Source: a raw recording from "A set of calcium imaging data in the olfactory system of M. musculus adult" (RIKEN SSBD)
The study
Two-photon GCaMP imaging in living adult mice, of olfactory sensory neurons or of mitral/tufted cell dendrites in olfactory bulb glomeruli, under controlled nasal airflow. Series vary airflow rate, odor, dilution, and periodic versus continuous airflow.

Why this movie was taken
It is one trial of many, not chosen for what it shows. Olfactory bulb, mitral/tufted cells (dendrites in glomeruli, inferred); GCaMP variant not recorded. Odor: acetophenone 1:100, inferred from the label "Acp100"; airflow continuous instead of sniff pulses, inferred from "Con". The odor itself may be pulsed. Stimulus times are not recorded; onset near 54 s is inferred from sampled trials of the series. Both panels show the same 509 x 24 µm strip. Top, gray: fluorescence, fixed contrast, lightly smoothed. Bottom: dF/F against the mean of 47-52 s, blurred 4 µm: black no change, red +30%, yellow +80%, white +150% or more (clipped), blue -25%, cyan -50%. Detector offset is not subtracted; motion and bleaching are not corrected. 207 frames, 0.106 s apart, each the mean of 3 scans, cover 47.0-68.8 s of a 76 s recording.

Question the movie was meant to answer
Does fluorescence change in this strip around odor presentation under continuous airflow, and if so where, when and in which direction?

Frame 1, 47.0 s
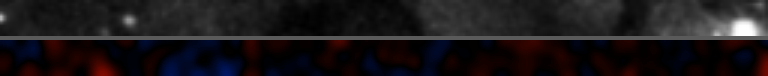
The strip crosses the glomerular layer of a living mouse's olfactory bulb, where mitral and tufted cells probably carry the GCaMP. In each glomerulus, axons of sensory neurons sharing one odorant receptor release glutamate onto the apical dendritic tufts of these cells. The depolarised tufts admit calcium, which GCaMP reports as brighter fluorescence. Periglomerular and short-axon cells can inhibit both the axon terminals and the tufts, so an odor may excite one glomerulus and suppress its neighbour below its resting activity. Sniffing normally delivers odor in pulses and drives the sensory neurons mechanically as well. Continuous airflow removes that imposed rhythm, so the trial asks what acetophenone does to these dendrites without it.

The dendrites are now at rest, before the inferred odor onset. Broad, faintly fluorescent stretches are probably glomerular neuropil, separated by darker gaps that could be glomerular borders or vessels. The compact bright spot near one end and the much brighter body at the other may be somata or thick dendrites packed with indicator. Departures from baseline are weak, patchy and of both signs, including a slight dip beside the small bright spot. One frame cannot separate spontaneous activity from photon noise or tissue motion, and no glomerulus-wide response is visible.

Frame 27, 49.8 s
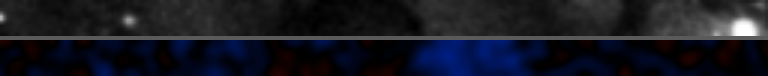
The dendrites remain at rest, with no lasting calcium change, but their resting fluorescence is not uniform from glomerulus to glomerulus. The neuropil just beyond the darkest gap, on the side toward the very bright body, dims weakly at 47.4 s, is close to its mean by 48.0 s, and dims again at 49.8 s. At 49.8 s the dip stops near that neuropil's border and largely spares the neuropil around the bright body, which suggests that one glomerulus shares a fluctuating input. If so, its tufts may have tonic calcium that falls when sensory drive pauses or periglomerular inhibition strengthens. Two brief dips do not establish a rhythm, and slight movement in depth could also produce them.

A weak, wider brightening at 48.8 s is gone by 49.3 s, and the earlier dip beside the small bright spot did not persist, so it was probably noise. Any odor-evoked suppression will have to outlast or exceed these spontaneous dips.

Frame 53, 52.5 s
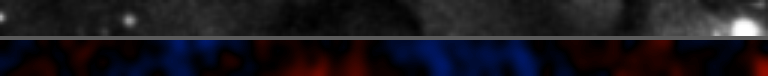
The dendrites are still in their resting state, with no sustained calcium change before the inferred odor onset. The neuropil just beyond the darkest gap, which dipped at 49.8 s, recovers within half a second, rises slightly above its mean at 50.5–50.7 s and is about 6% down again at 52.5 s. The clearest dip of this interval falls elsewhere: neuropil on the near side of the narrow gap sinks by about 10%, more in places, for some three frames around 51.3 s and is back by 51.6 s. Weak tonic input that waxes and wanes, through spontaneous sensory-neuron firing or periglomerular inhibition, could produce such dips.

The two stretches do not dip together, which suits inputs private to each glomerulus, but photon noise and slight movement in depth could also give brief local changes. A weak brightening beside the very bright body begins at 52.3 s and is still there at 52.5 s; it may be a slow drift or movement. An odor response must last longer than these half-second swings.

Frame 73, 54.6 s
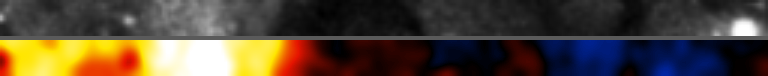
Acetophenone has probably reached the nose, and the tufts of at least two glomeruli are now strongly excited. Neuropil between the small bright spot and the large dark gap moves first, already 30–40% up at 54.5 s when tufts on the far side of the spot have barely stirred (+7%). By 54.6 s both stretches are bright throughout, so many dendrites share a sudden input. Sensory neurons sharing a receptor probably fire together and release glutamate, letting calcium into the tufts. The bright spots hold their positions, which argues against tissue movement.

The rise ends sharply at the large dark gap, as expected of a glomerular border. The broad neuropil next to the spot reaches about +140%, beyond +150% in part, while a narrower strip between it and the gap reaches about +95% and the tufts around and beyond the spot about +85%. These are probably separate glomeruli, or parts of them, with different sensitivity. The spot itself changes less, perhaps because its resting fluorescence is already high.

Neuropil flanking the narrow gap dims by about 9%, no more than earlier dips, so lateral inhibition is unproven. The brightening beside the very bright body peaked near +16% at 52.9 s and had faded by 54.5 s, so it was not a single-frame change.

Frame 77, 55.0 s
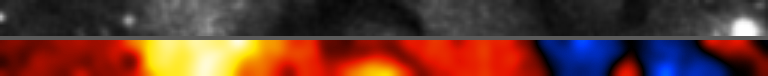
The odor response now recruits a further glomerulus with its own timing. Tufts beyond the large dark gap are near baseline at 54.6 s, brighten together by 54.7 s and reach about +80% by 54.8 s, then fall to about +30% by 55.0 s. A dome-edged patch inside the gap lights up slightly later, peaks at 54.9 s and is still bright, so the gap probably contains a dim glomerulus or its edge, and the response is wider than the first tufts suggested.

Tufts around and beyond the small spot fall from about +70% to below +20% between 54.8 and 55.0 s, while the broad neuropil between spot and gap stays above +100%. These unequal decays support separate glomeruli, whose sensory input and periglomerular feedback probably differ.

Neuropil flanking the narrow gap deepens to about −15%, near −25% in places, and stays low throughout, while the bright spots hold position. Lateral inhibition or reduced sensory drive is more plausible, but the dip has yet to outlast the resting swings clearly.

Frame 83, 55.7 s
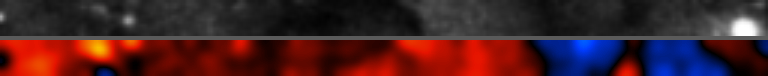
The excited glomeruli fire a second burst about 0.65 s after the first, each on its own schedule. Tufts around and beyond the small spot return near baseline by 55.1 s, jump by 55.3 s, pass +150% in part at 55.4 s, then decline; their second burst is clearly larger than their first. Tufts beyond the large dark gap also empty by 55.1 s but peak near +80% about 0.1 s later, a lag like that in the first burst. Such repetition suggests pulsed sensory input despite continuous airflow, from pulsed odor or breathing, or a circuit rhythm; two bursts cannot decide.

The tufts between spot and gap divide. The narrow strip beside the gap fires again in step, from about +50% to +105% at 55.3 s, whereas the broad neuropil by the spot barely pauses in its decline and falls to about +10% by 55.7 s, so its drive is already failing.

A compact body beside the small spot, not distinguishable during the first burst, fills with calcium in the second and stays raised as its neuropil fades. It is probably a soma or thick dendrite recruited only once input builds up, clearing calcium more slowly than the tufts.

Neuropil flanking the narrow gap holds about 15% down through both bursts. That now outlasts the resting swings, so sustained suppression is likely, through lateral inhibition or reduced tonic input, though a small depth shift remains possible.

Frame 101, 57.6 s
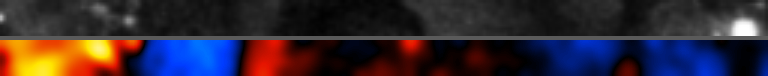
The excited glomeruli settle into a rhythm while one of their neighbours switches from excitation to suppression. Tufts around and beyond the small spot burst again at about 55.9, 56.5 and 57.1 s, and those beyond the large dark gap about 0.1 s after each. With the first two this gives five bursts, 0.6 s apart, so a common periodic drive is likely: pulsed odor or breathing, which this trial cannot separate. At 57.6 s the small-spot tufts are already climbing while those beyond the gap are at baseline, which fits the lag. The former keep 25–45% between bursts, while the latter empty almost fully each time, so they differ in clearance or in how completely their input stops.

The broad neuropil between spot and strip gives one last weak burst (+25% at 55.9 s), crosses below rest by 56.2 s and sinks gradually to about −25% by 57.6 s. Periglomerular inhibition, or sensory axons silenced by strong depolarisation, could do this. In other mice, calcium suppression in mitral/tufted tufts nearly always came with less glutamate input [PMC8059884], which favours lost sensory drive. The strip beside the gap still fires with every burst, but more weakly each time: about +80, +65 and +57%.

Neuropil flanking the narrow gap remains 10–20% down, strengthening the case for sustained suppression.

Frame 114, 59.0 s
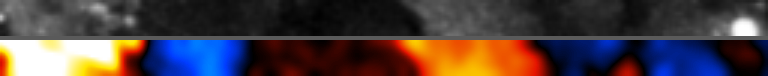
The two rhythmic glomeruli keep time through three more bursts, around 57.7, 58.3 and 59.0 s, with little sign that their response is wearing out. Tufts around and beyond the small spot pass +150% in part in each burst and keep about 30–35% between them, so their calcium does not clear before the next input. Tufts beyond the large dark gap still lag: at 58.2 s they are only just above baseline while the small-spot tufts are near +100%, then they reach about +70% by 58.4 s and empty by 58.7 s. A shared drive reaching receptors of different sensitivity, or different local inhibition, could set this delay.

The strip beside the gap, in contrast, is failing cycle by cycle. It still fires at the start of each burst, but its peaks shrink from about +42% to +30% and +16%, and it dips about 10% below rest in between. Its excitation adapts while its neighbours' does not, probably through receptor or axon adaptation or mounting local inhibition. Imaged glutamate input to other tufts includes adapting and facilitating kinds side by side [PMC8059884].

Between spot and strip, the tufts hold about 25–30% down with only a slight ripple, so their suppression is steady rather than pulsed. Neuropil flanking the narrow gap also stays about 10% down, while a patch in that gap brightens weakly with each burst.

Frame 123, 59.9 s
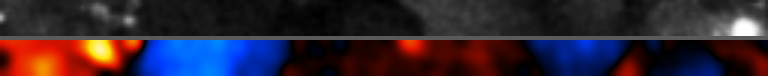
The excited glomeruli complete another burst about 0.6 s after the last, still in step, so their shared drive continues without clear fatigue. Tufts around and beyond the small spot fall to about +40% at 59.3 s, pass +150% in part again by 59.5 s and decline by 59.9 s. Those beyond the large dark gap are near rest at 59.4 s, climb to about +70% at 59.7 s, then drop close to baseline within 0.2 s. A fall this abrupt suggests input that stops sharply or is cut short by periglomerular inhibition, with calcium cleared quickly. Their peaks have stayed between about 70 and 80% in all nine bursts, so neither adaptation nor growing inhibition is evident there.

The strip beside the gap still fires early but reaches only about +10% at 59.5 s, then dips about 17% below baseline by 59.9 s. Its excitation may be giving way to inhibition or to loss of sensory drive.

Its neighbour toward the small spot stays suppressed by 25–30% through the whole cycle. That steadiness argues against breathing-related movement as the main source of the bursts.

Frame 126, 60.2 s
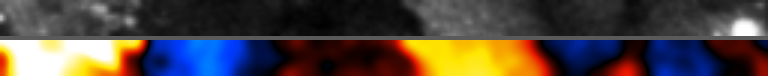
The excited glomeruli fire their tenth burst, about 0.6 s after the last, and both take up calcium faster than they usually clear it. Tufts around and beyond the small spot rise from about +35% to +100% within 0.1 s, and most pass +150% by 60.1 s. Those beyond the large dark gap are still only about 10% above baseline at 60.0 s, then reach about +45% and +75% in the next two frames. The lag of about 0.1 s therefore persists, probably because their sensory neurons respond later or local inhibition delays them. Onset latencies specific to each glomerulus are known, and sensory-axon timing largely accounts for them [PMC8059884]. Their climb matches the one before, so the timing is stable between cycles.

The strip beside the gap rises only from about −17% to just above baseline at 60.0 s, and has slipped back by 60.2 s. Its early firing has nearly gone, consistent with inhibition or reduced sensory drive. Its neighbour stays suppressed by 25–30%.

Neuropil on the near side of the narrow gap touches baseline in a single frame at 60.0 s and then dims again, which is within its resting flicker.

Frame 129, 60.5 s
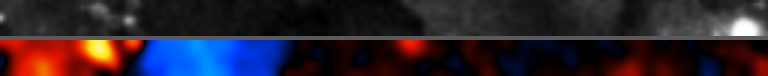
Sensory drive to both excited glomeruli has lapsed after the tenth burst, and their tufts clear calcium to different depths. Tufts beyond the large dark gap fall from about +75% to baseline within 0.3 s, mostly after 60.3 s, as if their input stops and calcium is removed quickly. Tufts around and beyond the small spot drop over the same time from above +140% to about +30%, so they keep a residue. The compact body beside the spot is still near +100%, which again suggests a soma or thick dendrite that clears slowly.

The strip beside the gap now sinks to about −20% and joins its suppressed neighbour, so its early firing has given way to suppression in this cycle.

Neuropil flanking the narrow gap returns to baseline as the bursting glomeruli empty. It had stayed about 10–15% down in the pauses between earlier bursts, easing slightly in the later ones, so its suppression is not simply part of each burst cycle. It may now be lifting as the odor's effect lapses, as lateral inhibition would if its source fell silent; a change in depth remains possible.

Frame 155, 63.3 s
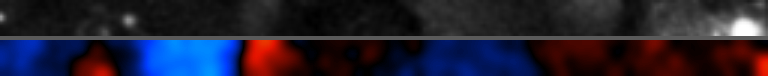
Acetophenone drive has probably ended: both rhythmic glomeruli fall silent, and the tufts between them part into opposite after-effects. Tufts around and beyond the small spot reach rest by 61.0 s, then settle about 10% below it, 15% at the deepest, while those beyond the large dark gap dip to about −15% at 60.8 s and then lie slightly below rest. Loss of tonic sensory firing, lingering inhibition or an after-hyperpolarisation could cause this. The compact body falls gradually from about +100% to +15% by 61.9 s, far slower than the tufts, supporting slow calcium clearance.

Small structures just across from that body brighten to about +50% at 60.7–60.8 s, exactly as the neuropil empties, and keep about +20%. They could be juxtaglomerular cells answering odor offset, a type known in mice [PMC3578271].

The strip beside the gap recovers from −20% to baseline by 61.0 s and climbs to about +35–40% by 62.5 s without visible bursting. Release from inhibition, rebound or a slow OFF input could drive this. Its neighbour stays about 33% down behind a sharp border, so these are probably separate glomeruli, and suppression outlasts the bursts.

Neuropil flanking the narrow gap stays near rest, so its earlier dimming was probably tied to the odor period.

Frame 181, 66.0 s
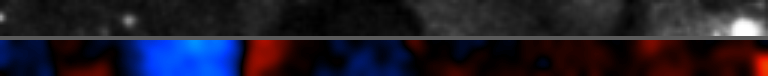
The odor-driven rhythm does not return, and the glomeruli move back toward rest at very different rates. The strip beside the gap holds a plateau near +40%, about +55% at its brightest, from 63.5 to 64.7 s, then falls smoothly to about +20% by 66.0 s. A rise and fall over several seconds is far slower than the bursts, so slowly fading inhibition or a delayed rebound is more likely than a new odor pulse.

Its neighbour stays about 30% down throughout, nearly six seconds after the last burst. Since its suppression eases by only a few percent as the strip quiets, the two are probably not simply inhibiting each other. This neighbour was strongly excited at onset, so its sensory axons may be desensitised and no longer supply tonic drive; persistent inhibition is also possible.

Tufts around the small spot recover nearly all their calcium, from about −9% to −2%, while those beyond the large dark gap only flicker weakly around rest, as before odor.

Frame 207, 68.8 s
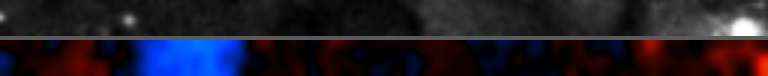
Most glomeruli are back near their resting calcium, but one remains suppressed when the movie ends. The tufts between the small spot and the strip beside the gap are still about 27% down behind unchanged borders, over eight seconds after the last burst, having regained only a few percent since their lowest point. Bleaching should not single out one glomerulus, and the bright spots hold position, so a lasting loss of tonic input is likely. Desensitised or silenced sensory axons could cause it, as could persistent inhibition; calcium alone cannot separate them.

The strip's tufts fade to a residue of about 10% by 67 s and approach rest by the end. Tufts around the small spot finish recovering, while those beyond the large dark gap only flicker.

Acetophenone thus probably evoked rhythmic excitation in two regions, excitation followed by prolonged suppression in another, and fading bursts with a slow rebound in the strip. The weak brightening around the very bright body, 10–20%, could be spontaneous activity or slow drift.

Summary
Sensory neurons sharing one receptor converge on a glomerulus, where they excite mitral/tufted dendrites while periglomerular cells inhibit them; GCaMP reports the dendrites' calcium. From 47 to 54.4 s the tufts only flickered weakly. At 54.5–54.6 s, tufts around the small bright spot and on to the large dark gap filled with calcium, those between spot and gap first, and tufts beyond the gap followed about 0.1 s later. The small-spot tufts and those beyond the gap then fired ten bursts, 0.60 s apart, until 60.2 s. The first grew after the opening burst; the second held steady near +70–80%.

Tufts between spot and gap behaved differently. The broad part, strongly excited at onset, lost its bursts within two cycles, fell below rest by 56.2 s, reached about −33% and was still about 27% down at 68.8 s. The strip beside the gap fired with every burst but ever more weakly, from about +100% to +6%, sank to −20% at 60.5 s, then rebounded to about +40% (63.5–64.7 s) and faded. The other tufts returned near rest. Input strength, adaptation, local inhibition and recovery therefore probably differ between glomeruli.

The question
Yes, fluorescence changes in both directions, starting at 54.5 s near the inferred onset. It rises rhythmically around the small spot and beyond the large gap (59.0 s), and rises then falls between them (54.6, 59.0, 68.8 s). Neuropil flanking the narrow gap dims by about 10–15% during the bursts and is at rest by 60.5 s; lateral shifts stay below 1 µm, but a depth change could contribute there.

The movie answers where, when and in which direction clearly, but attribution to acetophenone only partly. Stimulus times are inferred and there is no blank or repeat trial. The very even bursts could follow pulsed odor, breathing or, since continuous airflow is itself inferred from a label, imposed sniffs. Because the detector offset is not subtracted and the display clips at +150%, percentages probably understate the changes.

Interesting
1. Tufts between spot and strip switch from excitation to suppression that outlasts the bursts by over eight seconds. Desensitised or silenced axons, losing tonic drive, or persistent inhibition could explain it. In other mice, tuft suppression nearly always came with reduced glutamate input [PMC8059884], which favours the first. I am confident of the suppression, unsure of its cause. Test: image axons and tufts together across concentrations, with GABA receptors blocked.

2. Under one rhythm, glomeruli differ in timing and in adaptation. Tufts beyond the large gap lag the small-spot tufts by about 0.1 s in all ten bursts, and hold their size while the strip fades. Receptor sensitivity, axon adaptation or local inhibition could set this. I am fairly confident of the lag, although it is about one frame, because it recurs every time. Test: faster imaging with respiration and odor valve recorded, varying concentration.

3. The strip rebounds slowly after the bursts end, while its neighbour stays suppressed behind a sharp border, and small structures near the small spot brighten just as the last burst empties. This could be release from inhibition or an OFF input; juxtaglomerular OFF cells are known [PMC3578271]. I am fairly confident of the events, but one trial cannot show they recur. Test: repeat trials with varied odor duration, map glomerular borders in three dimensions, and silence periglomerular cells at offset.

